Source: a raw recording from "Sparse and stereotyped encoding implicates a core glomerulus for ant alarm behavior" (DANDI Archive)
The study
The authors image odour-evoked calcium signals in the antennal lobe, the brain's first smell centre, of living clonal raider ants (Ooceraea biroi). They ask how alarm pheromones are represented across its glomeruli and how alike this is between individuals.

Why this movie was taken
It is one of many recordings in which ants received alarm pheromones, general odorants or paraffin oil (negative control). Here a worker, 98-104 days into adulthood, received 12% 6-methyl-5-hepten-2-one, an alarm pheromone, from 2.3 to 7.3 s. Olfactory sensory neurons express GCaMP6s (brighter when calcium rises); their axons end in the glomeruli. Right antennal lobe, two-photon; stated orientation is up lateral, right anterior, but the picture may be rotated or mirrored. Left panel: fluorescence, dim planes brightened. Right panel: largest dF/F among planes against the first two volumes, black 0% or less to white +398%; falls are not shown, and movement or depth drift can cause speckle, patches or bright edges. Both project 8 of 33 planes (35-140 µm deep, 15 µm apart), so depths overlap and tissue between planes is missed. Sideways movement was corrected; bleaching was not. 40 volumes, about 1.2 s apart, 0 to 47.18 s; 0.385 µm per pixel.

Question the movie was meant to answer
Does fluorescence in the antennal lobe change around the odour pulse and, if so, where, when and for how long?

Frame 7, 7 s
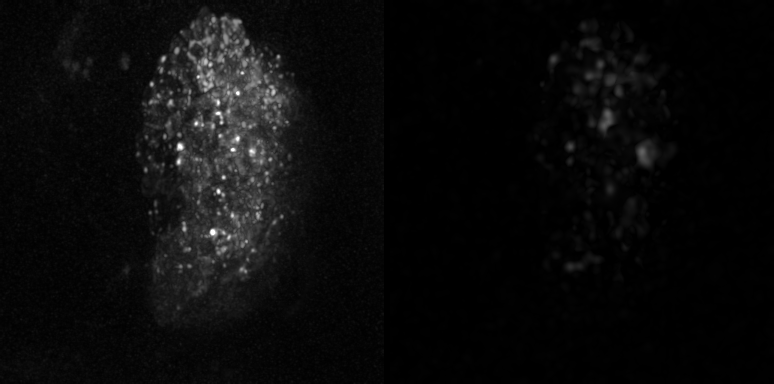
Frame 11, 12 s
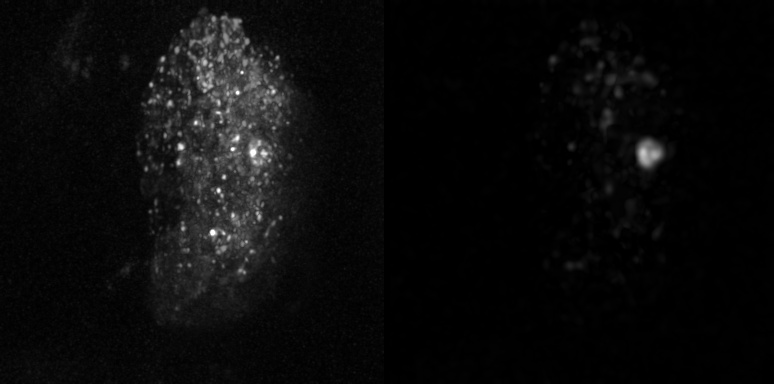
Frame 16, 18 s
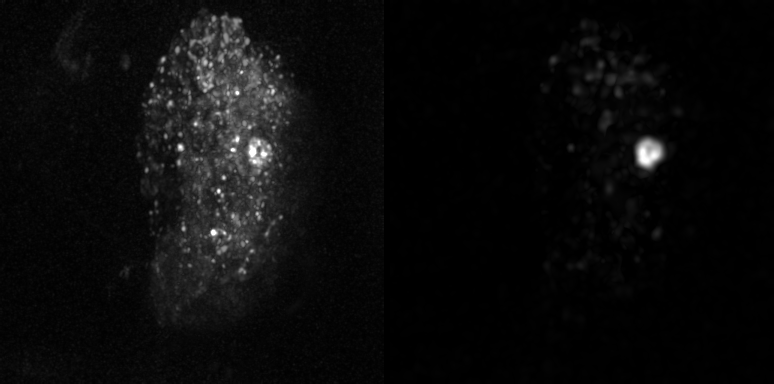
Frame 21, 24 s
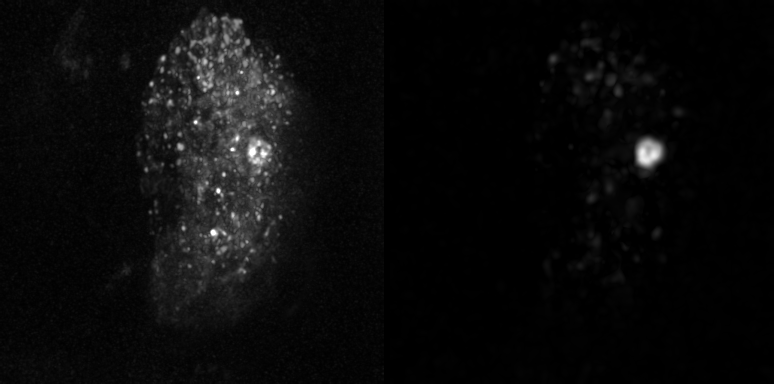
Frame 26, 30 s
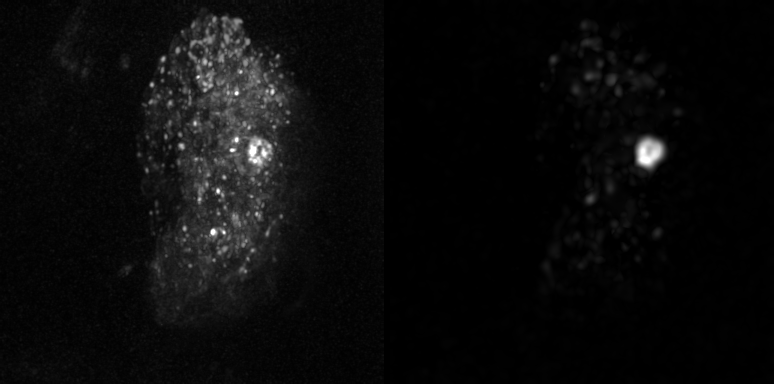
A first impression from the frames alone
Sensory-axon calcium stays high about 40 s after a 5 s alarm-pheromone pulse. Seen: the unit fills in by about 7 s, climbs to near the top of the dF/F scale by 17-18 s and is still at about four-fifths of its peak at 47 s, in a fixed place and also in raw fluorescence. Established: GCaMP6s usually decays within seconds once calcium falls, so indicator kinetics alone cannot give a 10 s climb and a long plateau. Inference: entry into the terminals outlasts the pulse. Lingering odorant, self-sustained firing, lost presynaptic inhibition or slow calcium clearance could be the cause. Earlier notes report a lasting rise at the same site in another recording of this ant and a similarly placed one in two other ants. A lasting input after a brief alarm signal could act as a short-term memory of alarm, which is speculation.

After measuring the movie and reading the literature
Ant smell-nerve endings stay active after brief odour
A five-second puff of the alarm odour 6-methyl-5-hepten-2-one makes one spot in the ant's smell centre brighten slowly and stay bright to the end of the recording, 40 seconds later, clearly in 4 of 5 recordings (2 of 3 ants), but whether the odour causes it alone, or simply lingers near the antenna, was not tested.

Three things limit this finding. No paraffin-oil trial could be opened, odour at the antenna was not measured in anything I could read, and one of three ants fails the drift test.

A rounded unit near the stated anterior edge of the right antennal lobe is barely visible before the odour, begins to fill at 7.3 s (the nominal end of a 5 s pulse) and brightens until about 41 s. At 47 s it is at 0.88 of its peak. Its late level is about three times baseline; no control position exceeds 1.32. The focus jumps early and bright pixels clip, but re-basing, unsaturated pixels and focus-matched frames agree. The projection is therefore unlikely to have made it, although slow drift runs in parallel.

With the main movie, 4 of 5 recordings with this odour show a lasting rise that beats every control position: three from this ant, including one at 0.75% that passes narrowly, and one from a second ant. In the third ant a unit fills in by eye, but drift elsewhere is larger. In the one 4-methyl-3-heptanone movie, from another ant, the strongest unit returns near baseline. Identity of the glomerulus across ants is inferred from position.

GCaMP6s decay of a few seconds (established knowledge) cannot hold this signal. With an assumed 2-4 s decay, late calcium entry is about four-fifths of maximum here and about two-thirds to three-quarters in the same-ant repeat; with 8 s it is about half in that repeat. Calcium entry outlasting the pulse is therefore well supported, but its level depends on an assumed constant, and the repeat declines after about 24 s.

What sustains it is untested. A late onset while a neighbouring unit had already responded, and a smaller tail at 0.75% that fades no sooner, favour slow events at the receptor or sensillum. However, the neighbour did not recur in the repeat, and the low dose is a single trial with a brighter start. A steady low residue from vials or tubing (layout in companion Methods) would look the same.

The source paper could not be opened and may plot this time course; that is inference. The nearest opened result is prolonged calcium in fly sensory axons (PMC5960692); a slow decline specific to one odour and glomerulus is also reported in this ant (PMC11265976). What remains is a strong example in the ant, for this compound, lasting at least 40 s. Alarm memory is speculation. The decisive tests are paraffin oil in the same ant, odour measured at the antenna, and imaging for minutes.

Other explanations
1) Odorant lingering in the olfactometer, tubing or airstream, about 30%. For: oil vial and shared manifold (companion Methods); the tail was clear in 4 of 5 trials with this compound. Against, weakly: the lower dose does not fade sooner (0.99 of peak, n of 1) and the neighbouring unit decays in the main movie. A steady residue is not excluded. 
2) Self-sustained activity among terminals or lost presynaptic inhibition, about 12%. For: slow growth, long tail. Against: smaller rise at the single low dose, and the decline in the repeat. Untested. 
3) Slow calcium clearance, about 13%. For: an 8 s assumed decay lowers the late entry needed to about half in the same-ant repeat. Against: it cannot alone explain the rise to about 41 s in the main movie. 
4) Drift, focus, bleaching or display, below 5% for the main movie. Against it: focus-matched frames, unsaturated pixels and re-basing agree. For it: the 0.92 correlation with the slow surround component. It is a live explanation for rec_16002033, where controls rise more than the unit, and could add to rec_15997941, where another spot (218,182) reaches a higher dF/F late and the margin over controls is small.

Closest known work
Nearest opened: PMC5960692 (passages). Fly sensory-neuron axons show 'on', 'off' and 'prolonged' calcium after 10 s odours, with pulses checked by photoionisation detector; it proposes that Kenyon cell bodies, not sensory axons, could hold odour identity. Same: calcium in sensory axons outlasting odour. Left as new: the ant, this alarm compound and a tail of at least 40 s, unless the unread source paper plots it. 
PMC11265976 (opened): same species, sensor and group. In old ants the PGb response to 3-hexanone declines more slowly. Same: odour- and glomerulus-specific slow decay. Differs: another odorant; no 40 s tail described in the text read. 
PMC6581506 (opened, passages): fly sensory axon calcium stays sustained during long stimulation while firing adapts. Differs: odour still present. 
PMC13561330 (opened, passages): mosquito CO2-sensing axons have recurrent synapses; persistent activity is suggested as a possibility. A mechanism lead only. 
Ultra-prolonged receptor-neuron responses in mosquito and fly are known to me from memory; searches 23, 24, 32 and 35 did not return those papers.

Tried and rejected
Display saturation: rejected with never-saturated pixels. Bad two-volume baseline: rejected by re-basing. Focus state: rejected for the main movie by comparing focus-matched late frames. Global brightening: rejected, the rest of the lobe falls by about 8%. Repeated frames: none. Indicator saturation as the only cause: weakened by the smaller lasting 0.75% response, n of 1. 
Results that went against my reading: rec_16002033 fails the control-position test; rec_15997941 passes only narrowly, and in its pixelwise late/early map the unit (1.33) is just below the 99th percentile (1.35); the same-ant 12% repeat declines after 24 s; the fast unit was not found again. 
Matching the 4-methyl-3-heptanone unit to the same glomerulus: not achieved. There a fixed 10 px ROI does not isolate the response (0.87 late/base); the smoothed dF/F trace at (246,157) is used.

